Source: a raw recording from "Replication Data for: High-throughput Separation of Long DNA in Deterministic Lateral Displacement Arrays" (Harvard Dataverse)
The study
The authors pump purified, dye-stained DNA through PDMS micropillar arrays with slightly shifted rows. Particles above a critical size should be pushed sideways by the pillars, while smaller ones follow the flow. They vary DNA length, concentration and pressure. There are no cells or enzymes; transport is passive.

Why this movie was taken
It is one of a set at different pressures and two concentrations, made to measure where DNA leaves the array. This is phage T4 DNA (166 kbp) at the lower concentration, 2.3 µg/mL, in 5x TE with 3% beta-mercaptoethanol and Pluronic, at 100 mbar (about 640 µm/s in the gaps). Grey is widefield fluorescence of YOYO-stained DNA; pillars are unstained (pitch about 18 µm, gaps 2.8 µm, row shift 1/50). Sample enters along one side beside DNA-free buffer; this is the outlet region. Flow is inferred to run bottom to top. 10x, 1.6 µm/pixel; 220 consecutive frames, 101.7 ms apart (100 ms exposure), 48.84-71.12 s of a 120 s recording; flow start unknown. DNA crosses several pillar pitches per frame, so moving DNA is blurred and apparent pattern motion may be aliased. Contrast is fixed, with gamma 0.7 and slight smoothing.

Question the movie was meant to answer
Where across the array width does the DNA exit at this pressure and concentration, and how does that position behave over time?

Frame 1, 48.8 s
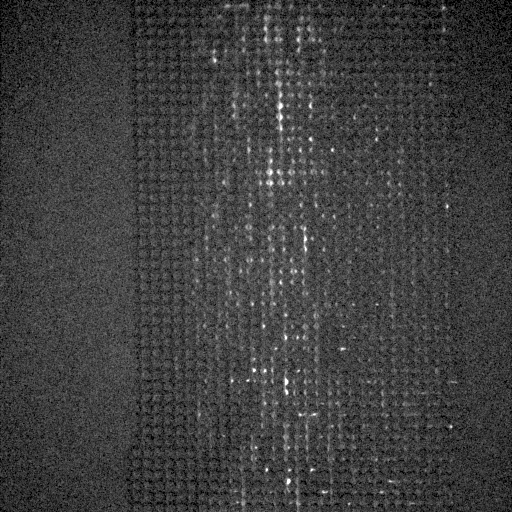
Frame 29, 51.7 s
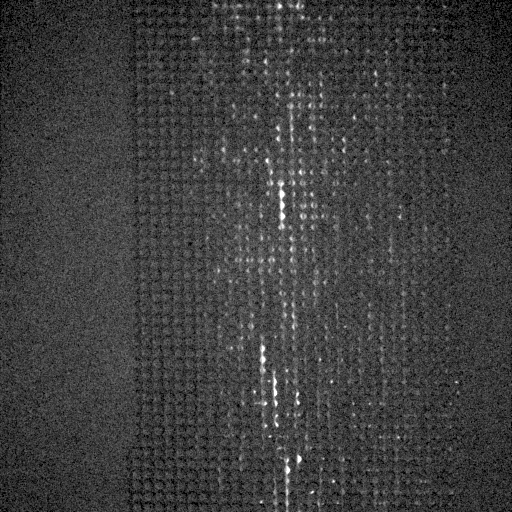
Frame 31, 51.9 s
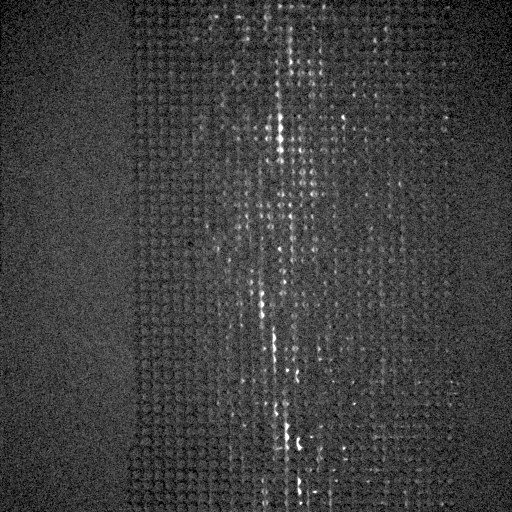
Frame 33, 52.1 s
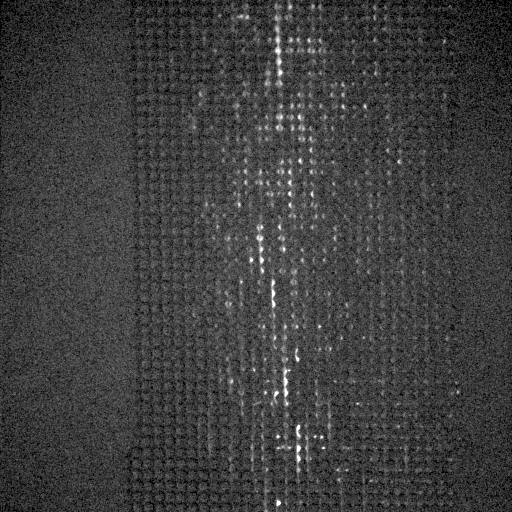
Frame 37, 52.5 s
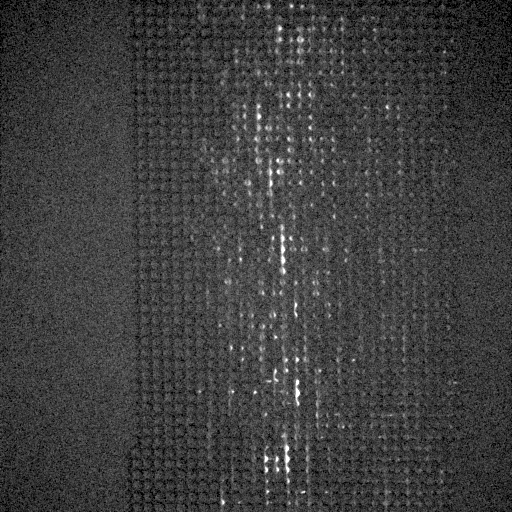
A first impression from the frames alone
One wall-side pillar holds DNA intermittently through the whole recording, not only in the two episodes already noted. Seen: bright spots or short bars appear outside the last pillar column at nearly the same site at about 52.1, 57.7-59.0, 63.4, 65.9-67.3 and 70.4-71.1 s, while most of that wall stays dark. A site visited this often by a sparse population points to a fixed local feature: a wall stagnation zone, a moulding defect or leftover DNA acting as a hook. Known: uncorrected array edges disturb flow and can trap particle paths. Inference: this pillar is a permanent slow loop that can delay and stretch DNA, so it may be a hidden source of shear damage or late elution.

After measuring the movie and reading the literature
DNA detours behind one leaky wall pillar
At one fixed spot on the device wall, DNA is repeatedly seen on the back side of the last pillar, first at its upstream gap and then, in 16 of 17 cases, at its downstream gap about a third of a second later, which fits a slow side-channel better than a hook or trap.

The cause of this feature could not be tested: there is no brightfield or bead image of the pillar, and its gaps are barely two pixels wide. What can be seen is where DNA goes.

Long DNA that reaches the far wall does not simply run along it. At one pillar, 5-6 rows downstream of the step in the wall, DNA appears behind the pillar again and again. The first reader saw it about five times. Measured, the two wall-side gaps are lit in 126 of 220 frames, in 25 runs, while gaps just up- and downstream are almost always empty. Local supply cannot explain this: the adjoining lane is at most about twice as occupied there as elsewhere.

In 16 of 17 cases DNA at the upstream gap is followed 2-6 frames later by DNA at the downstream gap; shifting one signal in time gives 7 on average and never more than 11. The lag is 0.36 s. Entry from the lane and return to it take about four frames each, against one to one and a half per row in the lane. At 50 mbar one compact spot can be followed in and out. Against a clean one-way loop, 5 of 22 downstream peaks have no upstream partner.

The lag shortens from 6.2 frames at 50 mbar (one passage) to 3.6 at 100 and 0.9 at 500. That is nearly inverse in pressure, but less than the listed speeds predict. A through-flow by-pass fits best. A hook or leftover DNA fits poorly, as no gap here is lit for more than 8 frames.

The site recurs in 2 of 4 other movies, with the same wall step and dust speck. It is the only active wall site at 50 mbar, dominant at 100, and one of many at 500, where some gaps stay lit for 25-35 frames. The two concentrated-sample movies show no wall signal, but the same pillar could not be found in them. So "fixed local feature" and "slow loop" are supported for this one pillar; "stagnation zone", "hook" and "one pillar only" are not.

Projection did not create it: single raw frames show it, though 100 ms exposure blurs bar lengths and the movie is a 22 s excerpt of 120 s. Shear damage is untested, and the paper reports no significant fragmentation at its highest pressure. A half-second delay is small beside an array transit of roughly half a minute (inference).

The source passages read do not mention it. Disturbed flow and particle blocking at array edges are known (PMC11506467); only this pillar's timed DNA passage is left as new. It is a useful device check and modest as science.

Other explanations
1. Closed stagnation zone or eddy: for, slower than the lane, 6 of 21 B peaks are followed by A, and the lag does not follow listed speed; against, 16 of 17 A-then-B, exit to the lane downstream, lag falls with pressure. About 9%.
2. Sticky spot, hook or leftover DNA: for, transit is slow, brief friction is not excluded, and at 500 mbar other wall gaps stay lit for up to 25-35 frames; against, at this site no gap is lit over 8 frames at 100 mbar or over 4 at 500, and quiet frames show no residual above neighbours, though those frames were chosen as quiet. About 6%.
3. Ordinary wall flux seen as unusual: against, neighbouring wall gaps are empty at 50 and 100 mbar; for, at 500 mbar the site does not stand out. About 3%.
4. Image artefact: against, the site follows the pillars by about 5.5 px in the 500 mbar movie; raw single frames show it. About 2%.
5. Designed edge geometry (rival about cause only): for, many wall gaps carry DNA at 500 mbar; against, identical-looking neighbours stay empty at 50 and 100 mbar. About 40%.
Claimed consequences: shear damage is untested; late elution by about 0.5-0.8 s for some wall-lane DNA against roughly 36 s for a 22.9 mm array at 640 um/s (inference). Bars at 100 mbar may be stretch or motion blur.

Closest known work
Nearest opened: PMC11506467 (passages), boundary correction in DLD. Same: uncorrected edges change flow, local critical size and particle paths, and particles block near the boundary. Differs: cells, design-level effect, no single-pillar by-pass or DNA passage times. What is left as new is only this one pillar's timed passage of single long DNA.
PMC10893274 (opened, passages): concentrated DNA in pillar arrays, DNA stuck at pillar trailing edges, dead zones and fabrication defects mentioned. Differs: viscoelastic, not a wall gap in dilute flow.
PMC9611613 (opened): source paper; no mention found.
PMC5658425 (not opened; in results of): sieve-based lateral displacement, distantly related.
No paper on a single leaky DLD wall gap delaying DNA turned up in 8 searches of titles and abstracts.

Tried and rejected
Tests that could not be run: brightfield or beads at the pillar, the full 120 s, the same pillar at high concentration. Resolving a pillar-shape defect: inconclusive. Share of wall-lane DNA diverted: noise floor similar to the signal, not reported (a check errored first). Wall pattern at 100 against 500 mbar: Spearman 0.24, p 0.14, so only this site carries over. At 500 mbar a fixed box scored the site lower (0.13-0.19) than a wider one (0.24-0.25). An earlier matching of every A peak to B within 1-7 frames was too loose and is replaced by the 2-6 frame window with a shift null. The earlier statement that the lag is inverse in listed speed is withdrawn. Wall-edge fit: jog confirmed, no local widening resolvable. High-concentration movies as replicates: not comparable.

